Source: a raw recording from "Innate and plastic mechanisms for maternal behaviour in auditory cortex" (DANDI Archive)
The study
Virgin female mice can learn to retrieve isolated, calling pups while co-housed with a mother and litter. The authors imaged excitatory or inhibitory neurons in the auditory cortex of female mice during pure tones, recorded pup calls and altered calls, to ask how much of the cortex's sensitivity to pup calls is innate and how experience and oxytocin shape it.

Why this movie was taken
It belongs to the baseline set, from pup-naive virgin NV41 (C57BL/6) before co-housing. Pure tones in half-octave steps were played; sound times are not stored. In vivo two-photon imaging of a calcium indicator (type not recorded) in inhibitory neurons: a cell brightens as calcium rises with firing. One grey panel, 3.9 frames per second; the clip runs 0 to 58.11 s, an excerpt (raw frames 857-1090 of 1450). A 7-frame (1.8 s) running mean and spatial smoothing blur brief events; fine flickering grain is photon noise. Contrast is fixed; motion and bleaching are not corrected. Scale is not recorded; the picture may be rotated or mirrored.

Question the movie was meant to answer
Does the brightness of any inhibitory neurons change during the tone session, and if so in which cells, when and for how long?

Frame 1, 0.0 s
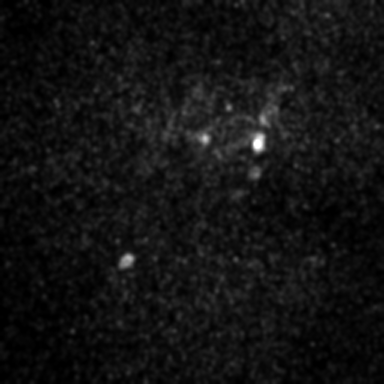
Sparse inhibitory neurons in the auditory cortex of a pup-naive virgin female carry the indicator here, while the excitatory neurons around them, known from other work to be the large majority of cortical cells, stay dark. In auditory cortex generally, tones reach such interneurons through thalamic and local excitatory inputs; when they spike, voltage-gated channels admit calcium, and the GABA they release limits how strongly and for how long their neighbours fire. The session asks which of them respond to pure tones before any experience with pups.

At this moment only a handful of cells stand above the background. One compact cell body is brightest, with a dimmer, rounder one beside it; a small bright spot lies across from them, either a soma clipped by the focal plane or a process, and a moderately bright cell sits well apart. Faint curved strands between the brightest cell and the small spot, and a brighter patch just beyond that cell, are probably dendrites or axons of labelled neurons.

A single frame cannot separate recent firing from heavy indicator expression or high resting calcium, so the brightest cell is not necessarily the most active. This pattern is the baseline: a rise and decay confined to one cell would point to firing.

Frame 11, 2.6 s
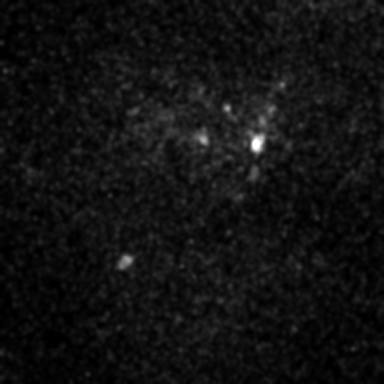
None of the labelled interneurons shows a firing-related calcium rise over these 2.6 s; instead they dip together and partly recover, so any tone played here left no response that can be told from movement. The distant cell loses about a quarter of its signal by 1.5 s, and the brightest cell sags by several per cent at about 1.0 s and is back by 2.3 to 2.6 s. Its centre is at display white and could hide a modest rise.

The smaller structures change more. The dimmer cell beside the brightest one loses about a third of its signal by 1.5 s and narrows from round to elongated; the small spot across from them dims by about a quarter and spreads, the curved strands become hard to follow, and another tiny spot nearby becomes brighter. Falling calcium after earlier firing could dim a cell or its processes, but should not reshape a soma. With outlines changing, the dips shared and the labelled cells shifting slightly together, the likelier cause is a small movement of the brain through the focal plane, which cuts thin processes and soma edges at a new depth.

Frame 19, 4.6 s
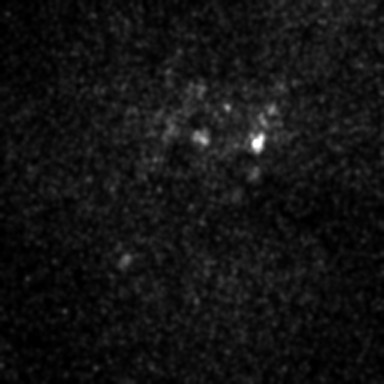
No labelled interneuron gives a clear firing-related calcium rise here; the focal plane probably keeps drifting through the tissue. The isolated distant cell dims steadily and its outline shrinks, while the small spot across from the brightest cell broadens from about 3.3 s into a brighter, two-lobed body. The brightest cell gains a more distinct lobe on one side, and the spot at the far end of the patches beyond it fades. Opposite changes in separate cells, together with changing outlines, fit a plane that leaves some structures as it enters others.

Falling calcium after earlier firing could still explain part of the distant cell's loss, and modest activity could add to the two-lobed body's gain. That body now looks more like a soma or two touching processes than a single neurite. If the distant cell recovers as this body narrows again, motion would be favoured.

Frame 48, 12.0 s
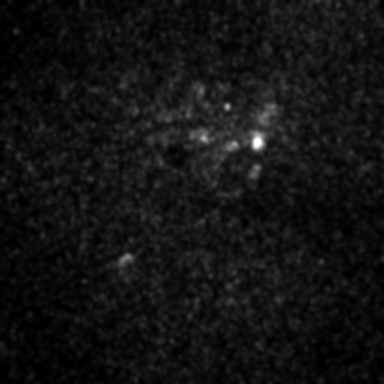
The labelled interneurons still show no rise and decay that can be assigned confidently to firing. The distant cell nearly doubles from its low point by 5.9 s, then loses about a quarter again by 7.7 s and afterwards varies as its outline becomes more elongated. The two-lobed body does not narrow at the same time, staying broad until it dims and flattens later, so the test set earlier supports motion only in part. A brief calcium rise in the distant cell remains possible.

As the distant cell brightens, a spot also emerges on the brightest cell's flank, shining from about 5.9 to 9.5 s. Local calcium entry in a process could do this, but its appearance within a frame or two of the distant cell's peak also suits a new depth. Between 10.8 and 12.0 s another small spot emerges between the two-lobed body and the brightest cell, while faint curved strands reappear below. Strands returning together with the new spot suggest the plane is again cutting through labelled dendrites or axons, although calcium could also brighten the spot.

A round dark gap beside the two-lobed body, clearest from 10.8 s, is probably an unlabelled soma or a small vessel excluding labelled processes.

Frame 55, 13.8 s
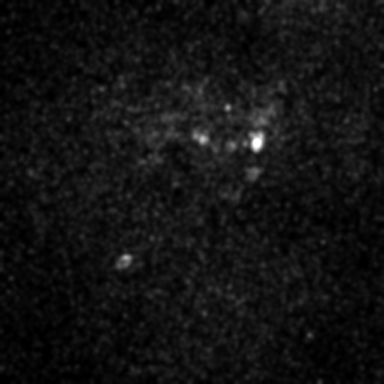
The interneurons again change together rather than one firing alone, so the tissue has probably moved to another depth, in steps between about 12.3 and 13.3 s. The distant cell turns first, by about 12.5 to 12.8 s, from a slanted streak into a rounder profile with one bright end and a dimmer middle. That would suit a plane nearer the centre of its soma, since many calcium indicators fill the cytoplasm but are kept out of the nucleus, though grain could mimic so small a dip.

Over the same period the two-lobed body becomes more compact and distinct, the brightest cell regains its side lobe, and its dim neighbour broadens. The spot between the two-lobed body and the brightest cell fades from about 13.0 s as a tinier one appears closer to that cell, the lower curved strands weaken, and the dark gap becomes less distinct. Calcium could fall in one process and rise in another, but it would not redraw several somata at once. Modest firing in the brightest cell or the two-lobed body remains possible, but no tone response can be assigned.

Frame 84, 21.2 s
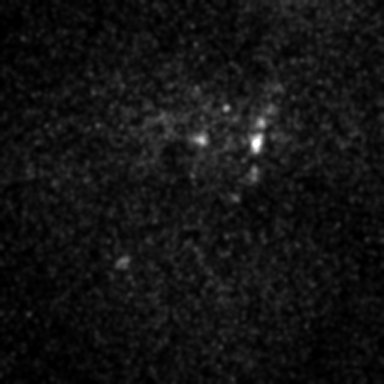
The interneurons still give no rise and decay that clearly reports firing. The distant cell and the two-lobed body both lose peak brightness near 16.4 s, but their total signal hardly changes because each spreads out, as a shift in depth would produce; a common pause in firing is not needed. The two-lobed body then merges into one compact profile and gains about a fifth by 20.5 s before flattening, while the distant cell, after recovering near 19.2 s, loses more than a quarter by 21.2 s. Weak activity could contribute to the first and falling calcium to the second, though the changing outlines again favour depth.

Beyond the brightest cell, the diffuse patch resolves into a short chain, whose nearest part is a distinct spot by 21.2 s. On the other side, the dim neighbour narrows and a small spot beyond it becomes clear from 20.0 s. These pieces form a shallow arc through the brightest cell, so some may be its dendrites entering the plane; many cortical interneurons have beaded dendrites. The neighbour called a cell earlier may therefore be a thick process. Local dendritic calcium could add to the new spots, but the brightest soma, at display white, cannot confirm it.

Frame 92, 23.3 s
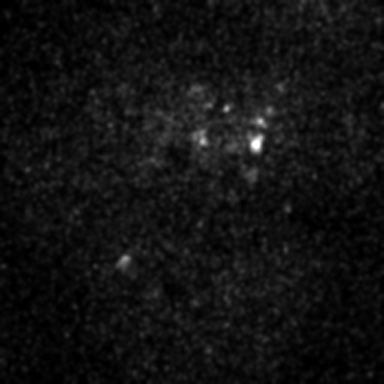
The interneurons again show no isolated rise and decay that reports firing; the plane probably shifts slightly through their somata and processes. The faint spot beyond the dim neighbour is nearly lost by 22.0 s, and that neighbour then loses its narrow bright part, leaving a weaker, rounder patch. On the opposite side of the brightest cell, the nearest spot of the chain persists. A tilted dendrite leaving focus on one side would look like this, though local calcium falling in that branch could too. The rounder patch also makes a blurred soma plausible again, so the neighbour's identity as a thick process remains unsettled.

From about 22.3 s, the two-lobed body dims modestly and changes from a flattened profile to an upright one, while the brightest cell regains its side lobe. The distant cell brightens slightly as it lengthens into a slanted profile. Weak firing could contribute to that gain, but the simultaneous reshaping of other cells argues against assigning it to a tone.

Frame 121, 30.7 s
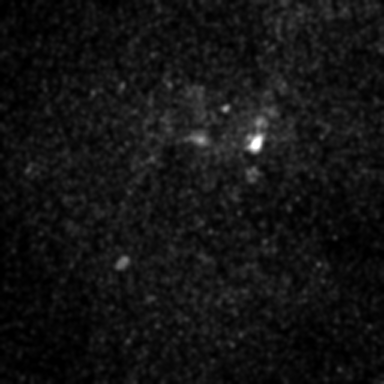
The interneurons still show no isolated rise and decay that reports firing, and the tissue is probably returning to a depth imaged earlier. The two-lobed body draws into a compact profile by about 27 s, then flattens from 29.4 s with a faint tail pointing away from the brightest cell. It also looked flattened near 12 s and 21 s. As near 12 s, a faint curved strand is again just discernible below it. A repeated outline suits the same slice through a soma and its process better than repeated calcium signals, though some activity could contribute.

The nearest spot of the chain beyond the brightest cell softens by 25.9 s, sharpens at 27.1 s and fades again by 29.4 s, as the next spot briefly strengthens. A tilted, beaded dendrite crossing focus could do this, but local calcium entry cannot be excluded. The distant cell ends as a smoother, slightly dimmer oval, and the brightest soma stays at display white, so neither yields an assignable tone response.

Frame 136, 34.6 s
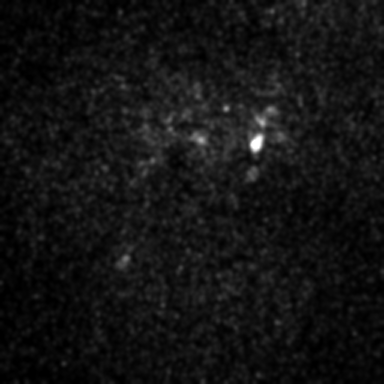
The interneurons again offer no isolated rise and decay that reports firing; a shift in depth probably brings more of the branch beyond the brightest cell into focus while other profiles leave. The two nearest spots of that chain sharpen from about 32.8 s and by 34.6 s nearly join, and a faint patch returns from about 31.5 s on the same cell's flank, near where one shone between about 6 and 9 s; the cell's side lobe later disappears. Calcium entering one dendrite could brighten the chain, but it would not remove a lobe from the soma.

The distant cell holds until about 33.0 s, then loses about a quarter of its signal by 33.8 s as its smooth oval shrinks to a weak slanted streak, an outline it also showed before 12.8 s. The two-lobed body, having lost its tail by 32.0 s, dims over the same second and partly recovers, and a separate tiny spot nearby weakens too. Falling calcium after earlier firing could contribute, yet no clear preceding peak marks such a decay, and a loss shared by separate structures favours another slice through them, so no tone response can be assigned.

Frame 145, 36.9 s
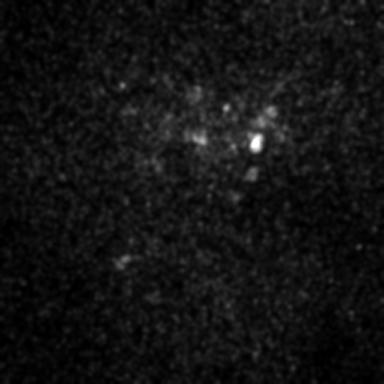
The interneurons still show no isolated rise and decay that reports firing; the plane probably shifts again through the branches around the brightest cell. The faint flank patch strengthens to about 35.3 to 35.8 s, then fades by 36.9 s as the cell's side lobe returns. Its brief course could be calcium entering a process, but the patch and lobe have now traded places in both directions, which better suits changing depth. In the chain, the nearest spot softens while the next becomes the clearer one, as expected if different parts of a tilted dendrite cross focus.

On the opposite side, the dim neighbour becomes slightly more compact and a faint spot beyond it emerges from 36.4 s, near where one was lost by 22.0 s. Its return modestly supports a fixed process there. The two-lobed body is a little brighter by 36.9 s, with a weak extension away from the brightest cell, and the distant cell's streak becomes kinked without clearly brightening. Neither yields an assignable tone response.

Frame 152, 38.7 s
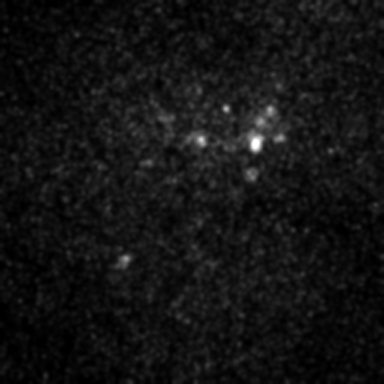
The interneurons still show no isolated rise and decay that reports firing; the plane probably moves again, mainly between 37.4 and 38.1 s. The faint spot beyond the dim neighbour and a weak, rounded profile beyond the two-lobed body are largely lost by about 38 s, while the two nearest spots of the chain separate more clearly. Losses and gains in different structures fit a tilted set of branches being cut at a new depth.

The flank patch returns as a compact spot by 38.4 s, yet the brightest cell keeps a faint shoulder. That weakens my earlier argument that patch and lobe trade places, so local calcium entry in this process is harder to dismiss.

The two-lobed body draws into a rounder profile with a brighter centre, and the distant cell becomes modestly brighter and more compact. Shared activity could contribute, but both gains accompany changes in outline, so no tone response can be assigned.

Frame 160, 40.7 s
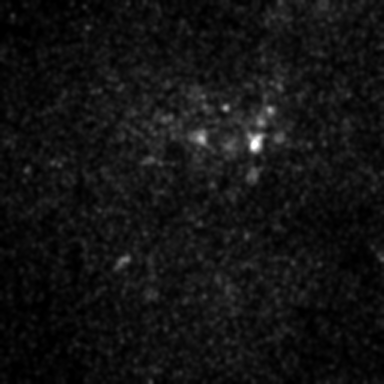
The interneurons still show no isolated rise and decay that reports firing; the plane probably moves again, now cutting where processes leave the somata. From 39.4 s the brightest cell gains shoulders, and by 40.4 s two short arms diverge from its body, probably the bases of dendrites. The two-lobed body softens by 39.4 s, then turns angular, with a faint tail angled toward the brightest cell's side, while a diffuse patch between the two grows rounder.

The flank patch stays distinct until 39.7 s and fades by 40.7 s, after the shoulders have appeared. Calcium falling in that process remains possible, but the reshaping around it favours depth. The distant cell narrows back to its slanted streak, so its earlier gain left no clear calcium decay.

The dim neighbour briefly shows a rim around a darker centre near 38.9 s before lengthening. An unlabelled nucleus would give that, tipping its identity back toward a soma, though grain could mimic it.

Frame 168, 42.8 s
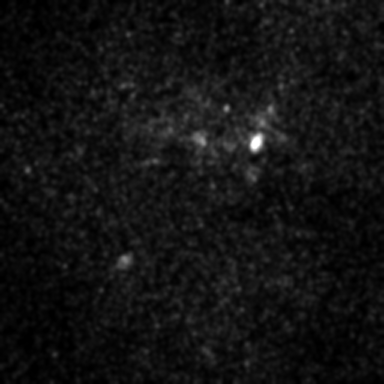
The interneurons still show no isolated rise and decay that reports firing; the plane probably leaves the dendrite bases seen at 40.7 s and cuts more squarely through the brightest soma. That cell loses its two arms by about 41.7 to 42.0 s and becomes a smooth oval, while its core at display white grows. Higher somatic calcium could enlarge the core too, but would not remove the arms.

Around it, the chain's outer spot blurs by 41.5 s and the chain becomes a thin, faint strand, the flank patch fades, and the two-lobed body dims and loses its tail. Falling calcium in these processes cannot be excluded, though no preceding peak marks a decay.

The distant cell broadens from its slanted streak into a rounder profile by 42.8 s. It did so near 13.3 s as well, but the brightest cell then gained a lobe, so this is not simply the same slice again. Some activity could contribute, yet no tone response can be assigned.

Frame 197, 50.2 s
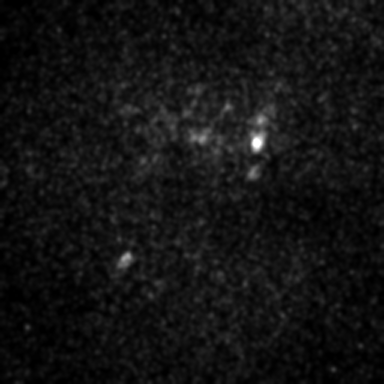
The interneurons still show no isolated rise and decay that reports firing until perhaps the very end, when the distant cell starts to brighten. It wavers within its earlier range: a little dimmer near 44 s, recovered with two bright ends by 45 to 46 s, dim again near 47.4 s, and up by about a third by 49.2 s. That last gain comes mostly from a longer, wider profile rather than a brighter one, and the brightest cell gains at the same time, so depth explains it well. After slipping slightly, the cell steps up by over a quarter between 49.9 and 50.2 s. Somatic calcium may be climbing, or the plane may be cutting more of the soma; a decay without reshaping would favour firing.

Elsewhere, changing depth also fits. The dim neighbour brightens by 45.3 s, thins to a faint streak at half that signal by 46.6 to 47.6 s, then doubles again as a compact body by 49.7 s, as a tilted process or soma edge crossing focus would. A tiny spot between the two-lobed body and the chain is sharpest near 48.6 s, then gives way to a faint strand by 50.2 s. It is probably a neurite first cut across, then lengthwise. The two-lobed body meanwhile broadens into separate faint lobes, and the brightest cell's saturated core shrinks.

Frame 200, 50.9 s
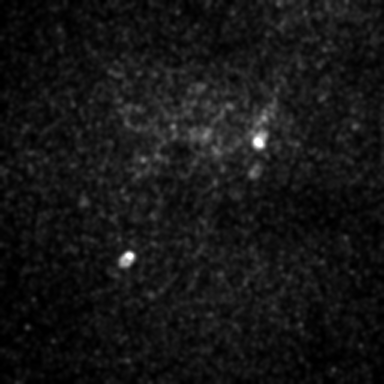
The distant interneuron is either firing or being brought into focus, and these frames do not separate the two. Its signal climbs through every frame and nearly doubles between 50.2 and 50.9 s, and one end of its soma reaches display white, brighter than at any earlier note. Spikes would open voltage-gated calcium channels and load the cytoplasm this way, and no other soma brightens comparably. The running mean spans 1.8 s, so the real rise is quicker than it looks and could be nearly abrupt. The cell keeps its slanted outline, only slightly fuller; the bright end beside a dimmer middle could be cytoplasm around an unlabelled nucleus.

Against a simple reading, all the labelled structures begin to slide sideways together in these same frames, by about a fifth of a soma's length so far and further than at any time before. The two-lobed body fades into a diffuse patch, the chain's nearest spot dissolves into a faint strand, and weak neurites become traceable elsewhere, so depth probably changes too. A plane moving onto a brighter part of the distant soma could therefore supply much of the gain. The animal may also have moved, which could shift the brain and change firing at once. Without sound times, a tone cannot be named as the cause.

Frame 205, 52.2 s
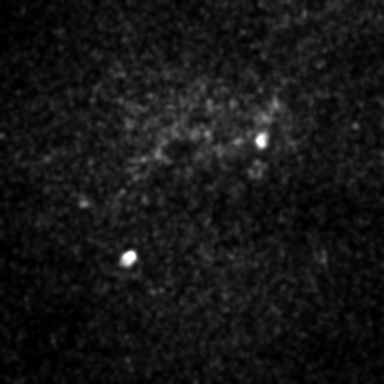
The distant interneuron reaches its brightest and levels off, which fits a calcium load at its height, but the tissue is still moving. Its bright end spreads across the soma until most of the profile is at display white by about 51.7 s, so the true peak is hidden. Most of the climb is over by 51.5 s, little more than a second after it began and no longer than the running mean, so the calcium need not have built up slowly. By 52.2 s the signal is at least three times its level at 49.9 s, a large change for a soma if the depth shift were only slight. The profile also widens by about a quarter, partly because it saturates and perhaps because the plane cuts more of the soma. The dimmer middle has filled in, so the suggestion of an unlabelled nucleus there is less secure, although saturation could mask it.

The field has now slid by over a third of a soma's length. The previously brightest cell does not share the rise: it loses its side lobe, narrows and dims slightly, while its dim neighbour fades into a patchy ring around a darker centre, favouring a soma over a thick process. The two-lobed body is almost lost, the dark gap gains a clearer rim, and a spot emerges between it and the previously brightest cell. So many changes at once keep a change of depth in play for the distant cell as well.

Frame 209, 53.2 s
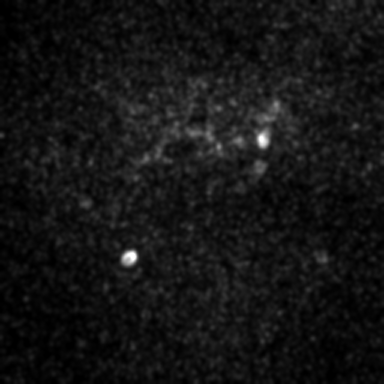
The distant interneuron begins to dim, as it would if it had stopped firing or slowed enough for pumps and exchangers to start clearing its calcium, but it does not dim alone. Its soma comes off display white from about 52.5 s, first at the end that filled last, and by 53.2 s a bright rim surrounds a dimmer, off-centre patch. Its signal is down by roughly a tenth, and the outline becomes slightly shorter and rounder. The dimmer patch has returned where it was before saturation, which revives the unlabelled-nucleus reading, although a slight shift in depth could also expose the nucleus.

Over the same second the previously brightest cell also loses about a tenth and most of its saturated core, and the whole field keeps sliding the same way. Two separate somata dimming together during a shift suggest that the plane is leaving both, so this fall is weak evidence of calcium clearance. The previously brightest cell regains an extension at one end, its dim neighbour closes from a patchy ring into a smaller, filled profile, and the dark gap's rim sharpens toward a spot on a neurite. A fall confined to the distant soma while the field is still would strengthen the case for firing.

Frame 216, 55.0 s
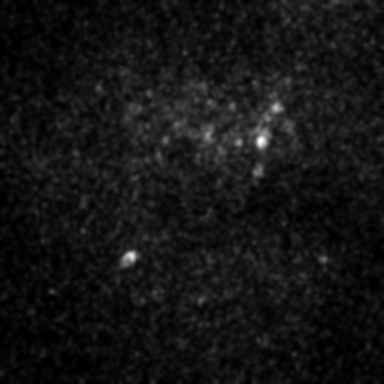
The distant interneuron keeps dimming, losing over a third of its signal between 53.2 and 55.0 s, which would suit calcium being cleared after spiking has slowed but can be explained in part by depth. The loss is uneven: one end stays bright while the opposite end loses most of its signal, the bright rim opens and the profile shrinks. The decay is incomplete, and its rate cannot be taken as calcium clearance alone.

The previously brightest cell has dimmed too. Its core leaves display white almost entirely by 53.8 s, and by 55.0 s it is about a fifth below its level at 51.5 s. The distant cell's fall is steeper, so some of it may be its own, but the direction is shared. The field reaches its furthest displacement, about half a soma's length, near 54 s and then starts back, so the plane was probably furthest from its usual depth here.

The chain beyond the previously brightest cell sharpens into a beaded line running almost to the soma, supporting a dendrite of that cell. Its dim neighbour stretches into a tailed profile near 54.3 s, then contracts, and the dark gap's rim breaks up. No other labelled soma shows a rise as large as the distant cell's.

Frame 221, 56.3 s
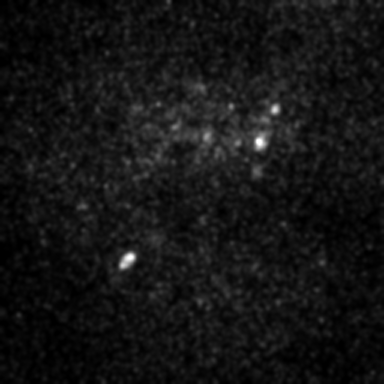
The distant interneuron brightens a second time, but as likely because the tissue is sliding back as because it fires again. Its soma stays dim until about 55.6 s, then gains in each later frame until one end and much of the body near display white at 56.3 s. New spikes would add calcium faster than pumps and exchangers remove it. Yet the profile lengthens as it recovers: the end that had gone dark fills in while the opposite edge gives way, which is what a slice moving through the soma would show. If so, some of the earlier dip was the plane leaving the brightest part of the soma rather than calcium clearance.

The whole field is returning over these same frames, having recovered nearly half of its displacement by 56.3 s. The beaded line beyond the previously brightest cell breaks up while its outer spot becomes compact and much brighter, peaking at about 56 s, as when a tilted dendrite is cut across, though local calcium could add to that spot. That cell's dim neighbour fades, the cell itself stays below its usual brightness, and a weak, diffuse patch appears near the distant cell, perhaps an out-of-focus process.

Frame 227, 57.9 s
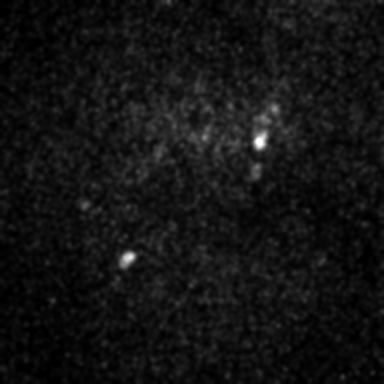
The distant interneuron holds its second bright phase for about a second and then loses over a quarter of its signal in half a second. Its soma stays at or near display white until about 57.3 s and dims to 57.9 s, more at first at one end, as pumps and exchangers could produce once spiking slows. The profile also becomes shorter and rounder, so depth may contribute. The field has almost stopped moving by then and the other bright soma does not dim, which makes this fall more likely to be the cell's own than the one before 55 s.

The climb to this second peak remains less secure. The previously brightest cell recovers over much of the same time, regaining its saturated core and a side lobe, and the chain's outer spot fades while the patch nearer that cell strengthens; its dim neighbour recovers as a brighter, upright profile. These suit a plane moving back toward its earlier depth, though calcium falling in the outer spot cannot be excluded.

Over the excerpt, only the distant cell gives a plausible firing signal, elevated from about 50.2 s with a dip near 55.5 s. Without sound times it cannot be called a tone response, and saturation could hide activity in the other bright soma.

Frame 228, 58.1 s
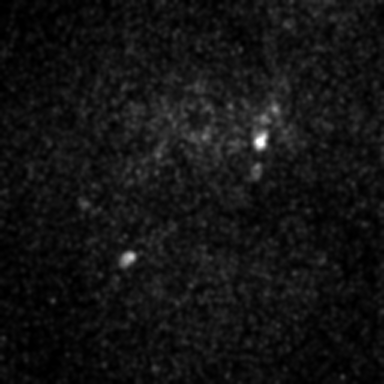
The distant interneuron keeps dimming on its own, most simply by clearing calcium from its second bright phase. Its soma loses about a sixth of its signal in this last quarter second, and nearly two fifths since 57.3 s, now including the end that had stayed brightest, while its outline and slant barely change. That modestly favours pumps and exchangers outpacing calcium entry over a change in depth, which reshaped the cell during the earlier dip. Neighbouring frames share six of the seven frames averaged, so a step this large means the true fall is steeper than it appears. Such speed would also suit a sudden movement, but the labelled cells stay almost in place here. The cell is still about twice its level before 50 s, though close to its level at 0.0 s, so the end of this phase falls outside the excerpt.

The other bright soma keeps some display white and its side lobe and shows no matching fall, so a general loss of signal is unlikely, although saturation could hide a small one. Its dim neighbour again has a faint rim around a darker centre, which slightly favours a soma with an unlabelled nucleus.

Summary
Sparse interneurons of the auditory cortex carry the calcium indicator. When such a cell spikes, calcium enters through voltage-gated channels and pumps and exchangers then clear it, while released GABA restrains its neighbours. From 0 to about 50 s no labelled cell gave a rise and decay that could be assigned to firing. Somata and neurites instead changed outline repeatedly, best explained by tissue moving through the focal plane. The distant cell then brightened at least threefold between 49.9 and 52.0 s, most of it within little more than a second, dimmed until about 55.5 s, rose to a second peak near 57.2 s and had lost nearly two fifths of that by 58.1 s.

Two calcium loads could produce this course, but the tissue moved at the same time. The whole field began to slide as the cell began to brighten, went furthest (about half a soma's length) near 54 s and then came partly back. The other bright soma dimmed by about a fifth during the first fall and recovered around the second rise. Those two phases therefore owe much to depth. The first rise and the last fall are not shared by that soma, and are the best evidence of firing.

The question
The movie answers this partly. One interneuron, the distant cell, clearly changes brightness late: compare 38.7 s (dim), 52.2 s (at display white) and 58.1 s (dimmer but still bright). It stays elevated from about 50.2 s to the end, with a dip near 55.5 s; its small gain from 48 to 49.9 s lies within its earlier range. Firing is plausible, and somata about 10 µm across usually change little when displaced by a few microns (PMC7318612), but the size of this shift in depth is unknown, and at 0.0 s the cell was already nearly as bright as at the end, with a similar outline. The two-lobed body, the dim neighbour and several small spots also change, mostly with reshaping. The other bright soma is saturated for most of the excerpt, so modest activity there would be hidden. Without sound times, nothing can be called a tone response.

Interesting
1. The distant interneuron's first rise starts as the tissue starts to slide. If it is firing, the cell may have been driven by arousal or by the animal's own movement rather than a tone; in auditory cortex, individual somatostatin interneurons can become either more or less active on passing into high arousal (PMC10216262). The class of this cell is unknown. Confidence is low to moderate, since a shift in depth could do much of the same. Test it with a calcium-insensitive second fluorophore, motion tracking, and pupil and locomotion records.

2. The beaded chain reaching almost to the brightest soma near 55.0 s is probably its dendrite, with moderate confidence. Its spots brighten separately, as does a spot on the soma's flank near 6 to 9 s and again near 36 and 39 s. This could be local calcium entry; confidence in that is low, because a tilted branch crossing focus would look alike. Fast volumetric imaging with a structural marker would separate them.

3. A dark gap, rimmed by faint labelled structures at 52.2 s, could be an unlabelled excitatory soma surrounded by inhibitory processes, or a small vessel. I cannot choose between them. A dye in the blood plasma would reveal a vessel; a nuclear or excitatory-cell marker would reveal a soma.

